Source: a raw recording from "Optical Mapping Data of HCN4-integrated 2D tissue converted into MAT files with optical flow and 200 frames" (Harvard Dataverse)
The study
A deposit of 25 high-speed optical mapping recordings of cultured 2D cardiac tissue described as HCN4-integrated (HCN4 is a pacemaker channel), with computed optical flow (not shown). The project README lists neonatal rat ventricular cardiomyocytes and calcium imaging; both are inferred to apply here.

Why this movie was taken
It is one of the collection, not chosen for what it shows; recordings sharing a code are mostly thought to be repeats of one tissue. The code is undocumented (perhaps dish or camera position). Single panel; grey level is the authors' normalised signal, brighter meaning higher intracellular calcium (inferred), at fixed contrast from -0.4 (black) to 1.0 (white). It shows change over time, not anatomy or single cells. There are 300 frames, each the mean of two stored frames (201-800 of 1500), 164 x 164 pixels enlarged 2x; the README lists a 3 x 3 pixel spatial filter. The baseline was removed, apparently by a temporal high-pass filter, so darkening after a bright phase and slow recovery may be artefacts; dark grey can be resting tissue or no tissue. Frame rate, pixel size, indicator, HCN4 cell location and any pacing or drug are unknown.

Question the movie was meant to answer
None is stated; it can be used to ask where, when and in what pattern the calcium signal changes across the tissue.

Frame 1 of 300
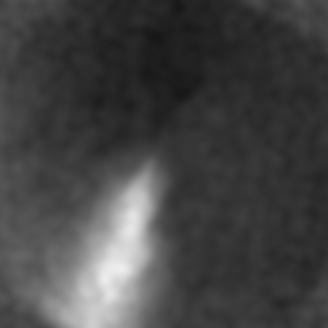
The tissue is a cultured sheet of cardiac cells, probably neonatal rat ventricular myocytes, working as an excitable medium. In such cells, an action potential opens L-type calcium channels, and the entering calcium triggers ryanodine receptors to release more from the sarcoplasmic reticulum. SERCA and sodium-calcium exchange then clear it. Gap junctions pass depolarising current to neighbours, so excitation travels as a wave trailed by refractory tissue. HCN4 carries the inward "funny" current that helps pacemaker cells depolarise spontaneously; where it is expressed here is unknown. The recording can show where calcium waves arise, which way they travel and whether they repeat.

At the start, the sheet is already active but not in unison: a band of myocytes has high calcium, while most of the field is low. The band narrows to an end inside the field instead of crossing it. That could be the free end of a broken wave, which might pivot and re-enter, or a wave meeting refractory or poorly coupled tissue, or a local response. One flank is steeper than the other, perhaps marking the front, but a single frame cannot give direction. The darkest tissue, beyond the tip, may have fired recently, though baseline filtering can produce the same undershoot.

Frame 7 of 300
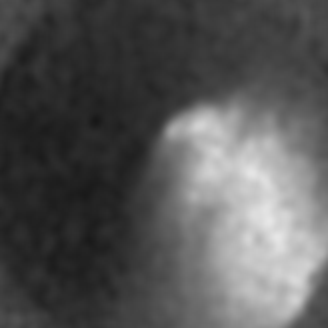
The wave is propagating and appears to be pivoting around its inner end. The myocytes ahead of the steep flank switch on in sequence, so that flank was indeed the front, while those behind it lose calcium as SERCA and sodium-calcium exchange probably clear it. The outer arm sweeps counter-clockwise to a sharp boundary, perhaps the culture edge, while the inner end moves much less, advancing and then starting to hook over. This favours the broken-wave reading over a local response, though a full turn is still needed to show re-entry.

The darkest sector has shifted the same way, now lying where calcium was still falling at the start. That fits tissue that fired earlier in the same circuit, even if filtering exaggerates the dip. The active band also widens because its front outruns its tail, perhaps as it enters better-recovered tissue. A notch splits the front for several frames and then largely fills, suggesting locally delayed conduction through uneven coupling or recovery.

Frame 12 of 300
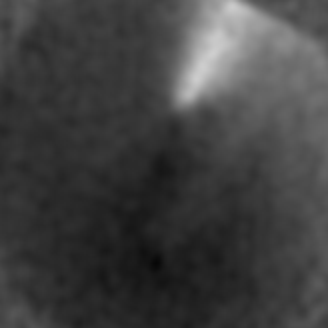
The wave keeps turning counter-clockwise, but its excited band is now shrinking. The outer arm quickly recruits the last quiet myocytes between its frame 7 front and a second stretch of sharp boundary. The signal again stops abruptly there, strengthening the culture-edge reading. The front then advances more slowly while calcium falls across much of the tissue behind it, leaving a narrow active strip with a dim, still-declining region on its trailing side. Slower conduction would shorten the wave in this way, perhaps because the front is meeting incompletely recovered or weakly coupled cells; the frames cannot distinguish these.

The apparent hook at the inner end did not continue around. Those cells dimmed, the front straightened, and the tip shifted outward along the arm. A free end is vulnerable because few excited cells must supply current to many resting neighbours. The wave could still re-enter or fail, since no full turn has been seen.

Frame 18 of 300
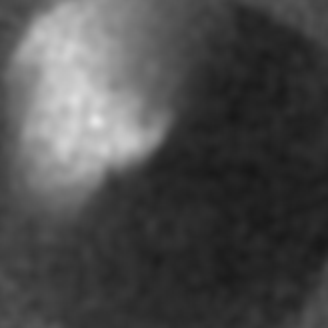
The wave has not failed: it keeps turning counter-clockwise, and its excited band broadens again as the front advances faster than calcium falls behind it. That reverses the narrowing seen by frame 12 and suggests the front has reached better-recovered or better-coupled myocytes. The outer arm now meets a curved limit that probably marks another part of the culture edge, while the tissue it swept earlier has returned to low signal.

The inner end behaves less like a point pivot than a front running along a barrier. Activation extends down an oblique line from the old tip but creeps only slightly across it. This could be a line of functional block, with still-refractory cells beyond it, or a strip of weak coupling. A small group of cells beside the line stays bright after tissue further back has dimmed, probably because they fired late. If the front rounds the line's far end, it could re-enter; that turn has not happened yet.

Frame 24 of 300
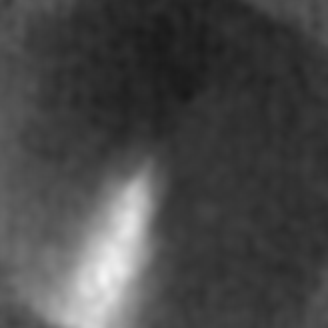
The wave completes its first visible turn, and the oblique line next to the tip behaves as the line of block suspected earlier. Myocytes along one side of it fire in sequence from about frame 13 to 19, yet those directly opposite are still low at frame 24. The tip slides down the line by roughly a third of its length and is only now rounding the lower end. Beyond that end, on the line's continuation toward the culture edge, the front does pass broadside, but slowly. The outer arm meanwhile runs quickly down the near side to another curved, probable culture edge. The notch along the front fills, so those myocytes were late rather than inexcitable.

During this slow crossing, calcium falls throughout the large region behind, leaving a narrow bright strip that later thickens slightly. Slow conduction at a turn is expected where a few excited cells must charge many resting ones, though incomplete recovery, uneven coupling or cell direction could also contribute.

By frame 24 the arm again covers almost the same myocytes as at frame 1, after they had returned to low calcium in between. The tissue has been re-excited by the turning wave, as re-entry requires, though one turn does not show that it will last.

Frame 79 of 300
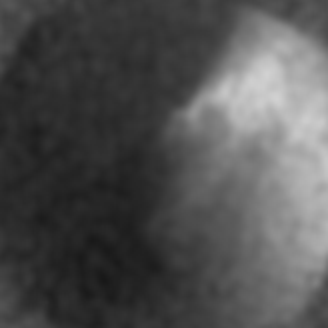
The wave keeps closing its circuit, so this sheet sustains re-entry: a counter-clockwise spiral, or rotor, in which each front returns to cells that have recovered enough to fire again. From frame 56 to 79 the active arm sweeps all the way around and returns to almost the same shape, about 23 frames per turn; frame 70 also closely matches frame 24, two such turns earlier. Such rotation needs no pacemaker once running, so it says little about HCN4.

The core is a line of conduction block, a little over a quarter of the field long, rather than a point. Each turn, activation travels along one side of the line, rounds its end and returns along the other, so facing myocytes fire about 8 to 15 frames apart. In HL1-6 cell cultures, re-entry cores were likewise thin lines of functional block (PMC6004038). The excited band narrows twice per turn as the front passes slowly beyond each end of the line, and broadens between. Away from the core the front moves about twice as fast roughly parallel to the line as across it. That fits faster conduction along aligned myocytes, though alignment is not visible. The notches also recur in place, favouring fixed differences in coupling. My earlier explanation of broadening by better recovery therefore now looks less likely.

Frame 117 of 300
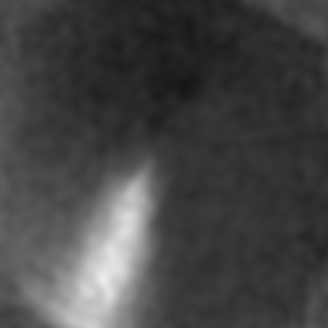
The rotor continues without any lasting change: the tissue is in steady re-entry, completing a little more than one and a half further turns. The wave at frame 117 nearly matches its shape and strength at frame 94, so the period is still about 23 frames. Its tip keeps circling the same central line of block, with the delay between the line's two sides unchanged, and the excited band again thins near frames 105 and 117 and broadens between them. The front also splits near the core around frame 97 and has largely rejoined by frame 100. This repetition supports fixed conduction differences, although a block line can also renew itself: fronts arriving on each side may find the other side still recovering.

Calcium falls across most of the sheet before the front returns, so myocytes probably have time to recover, although calcium does not directly measure refractoriness. No obvious alternation in beat strength appears, and no separate site fires ahead of the wave. Any HCN4-driven pacemaker cells here would probably be reset by each passing front before they could fire on their own.

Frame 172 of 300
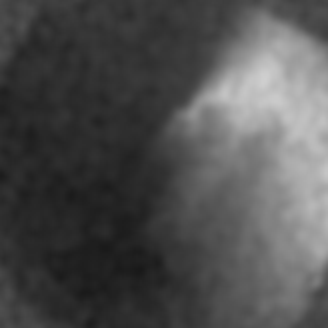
The same rotor keeps driving the sheet, with no visible change over a little more than two further turns. The wave at frame 163 nearly repeats frame 117, two 23-frame periods earlier, and frame 172 nearly repeats frame 149, so the circuit neither speeds up, slows, drifts nor breaks up. The front still splits beside the core at frame 166, the same phase as at frame 97, and has largely merged by frame 172. Together with the two thin phases about half a turn apart (frames 152 and 163), this strengthens the case for fixed coupling and direction-dependent conduction shaping each turn.

The similar transients on each pass suggest that myocytes restore a similar releasable calcium load between fronts, with SERCA reuptake probably balancing release. Baseline filtering could hide a slow rise in resting calcium. Steadiness alone cannot tell a core anchored by structure from a rotor that is intrinsically stable.

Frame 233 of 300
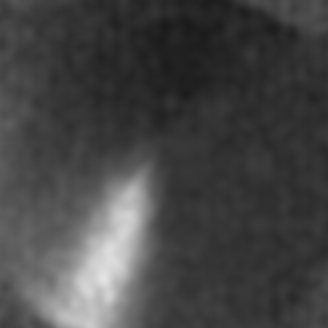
The same rotor still paces the whole sheet after a little over two and a half further turns, with no visible slowing, drift or break-up. The wave at frame 219 nearly repeats frame 172, two turns earlier, while frame 233 closely matches frame 210 but perhaps lags it slightly. The period is therefore 23 to 23.5 frames, and this difference is too small to show slowing.

The arm is thin at frames 210, 221 and 233, so its two half-turns take about equal time. One patch of poor coupling on one side of the core would tend to delay only one half. Direction-dependent conduction fits better: the front is slow wherever it travels across the direction of the block line and about twice as fast along it. The notch beside the core returns at frames 213 to 216 and again largely fills by 219.

About ten turns around the same line of block show a stable core, but not that a structure holds it. In three other recordings of what appears to be this sheet, the rotor's line lies elsewhere with a similar tilt, and waves pass this site with only 1 to 2 frames of delay. The block here is therefore probably functional, with no lasting gap in the tissue. Each front meets myocytes whose calcium is low again, probably leaving an excitable gap that helps re-entry persist.

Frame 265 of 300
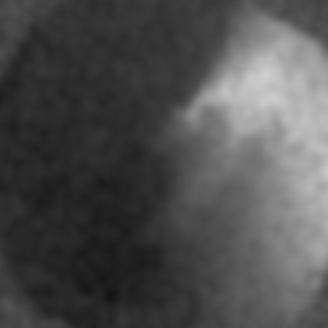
The rotor still controls the sheet after almost one and a half more turns, with its period and core unchanged. Frame 256 repeats frame 233, and frame 265 repeats frame 242, both 23 frames apart, so myocytes keep recovering in time for the next front. The arm narrows again at frames 245 and 256, beyond opposite ends of the core line, as before.

The recurring notch proves to be a strip of late-firing cells that the front passes through from its inner to its outer part. At frame 259 the cleft separates the part of the front beside the core from the outer arm, and by 262 it has moved outward to other cells along the strip. Each group in the cleft lights up a frame or two after the cells flanking it, peaks between about frames 260 and 264, and is already losing calcium by frame 265. The delay is thus mainly in when the cells are excited, as they do release calcium, although the inner part of the strip gives a somewhat smaller rise than its surroundings. Uneven coupling remains the likeliest cause, and here it roughens the wave without breaking it.

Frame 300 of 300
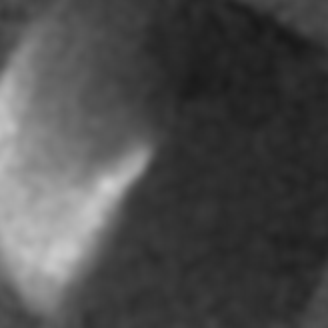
The rotor is still running when the recording ends, after about one and a half more turns and roughly 13 in all, so the sheet has remained in self-sustaining re-entry throughout. Frame 300 nearly repeats frame 277, with its outer front perhaps slightly behind, consistent with a period just over 23 frames rather than real slowing.

The myocytes again conduct unevenly. The active arm is narrow at frames 280 and 291, on opposite sides of the core, but broad at 286 and 297, when the front recruits large areas quickly. The cleft beside the core returns at 283 and is largely filled by 286. A small group of bright cells beside the oblique line also recurs in place at 277 and 300, probably a fixed local difference in firing time or calcium signal.

The movie thus supports tissue structure shaping each turn. It does not show how the rotor began, or whether HCN4 helped start it.

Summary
This sheet, probably of neonatal rat ventricular myocytes, behaves as an excitable medium. Excitation presumably spreads through gap junctions, and each action potential triggers a calcium rise that SERCA and sodium-calcium exchange then clear. A wave with a free inner end is already present at frame 1. It turns counter-clockwise around an oblique line of conduction block, a little over a quarter of the field long, running along one side, rounding one end by about frame 12 and the other around frame 24. By then it is re-exciting almost the same cells as at frame 1, and later frames show the turns repeating, so the sheet is in sustained re-entry (a rotor).

The kymograph shows 13 evenly spaced calcium transients from about frame 3 to frame 282, giving a mean period of about 23.3 frames. Frame 233 nearly repeats frame 1 ten turns later, with the tip in almost the same place. The rotor is still turning at frame 300. Myocytes return to low calcium between fronts, so they probably recover in time to be re-excited. Facing cells across the block line fire about 8 to 15 frames apart on every turn. The active arm narrows twice per turn and broadens between, probably because conduction speed depends on direction.

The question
The movie answers this partly. The pattern is clear: one counter-clockwise rotor turns around a stable, line-shaped core and activates the visible sheet once every 23.3 frames or so. Frames 1, 18 and 79 show different phases of the turn, frames 1 and 233 show that it repeats, and the kymograph shows its regularity. Where the signal changes is also clear, with sharp limits that probably mark the culture edge.

The movie does not show where or how activity began, because the rotor is present from the start. Without frame rate or pixel size, there is no rate in hertz or absolute conduction velocity. It gives no evidence about HCN4, since re-entry needs no pacemaker. Baseline filtering limits what can be said about resting calcium.

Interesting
The core is a line of block that is probably functional. Three other recordings of what appears to be the same sheet also show counter-clockwise rotors around similarly tilted lines, but in other places, and there waves pass this movie's line with only 1 to 2 frames of delay. In HL1-6 cultures, cores were also lines of block, and former core sites conducted normally afterwards (PMC6004038). I am confident that the block is not a permanent gap, less so of what holds it in one place. Voltage imaging could show whether cells on the line are refractory, and timed stimuli that reset the rotor would reveal an excitable gap.

The arm thins twice per turn, beyond opposite ends of the line (for example frames 221 and 233). Away from the core, fronts move about twice as fast roughly parallel to the line as across it, and the other recordings show the same slow direction. This suggests that aligned myocytes conduct faster along their axis than across it. I am confident of the pattern and fairly confident of the cause. Pacing from several sites, then staining for actin and connexin43, would test it.

A cleft of late-firing cells recurs beside the core (frames 97, 166, 213, 259 and 283). Its fixed place suggests locally weak coupling, perhaps fibroblasts, and its inner part also gives a smaller calcium rise here and in recording 1225. I am confident that it recurs, less so of why. Voltage imaging with cell-type staining of the same spot would help.

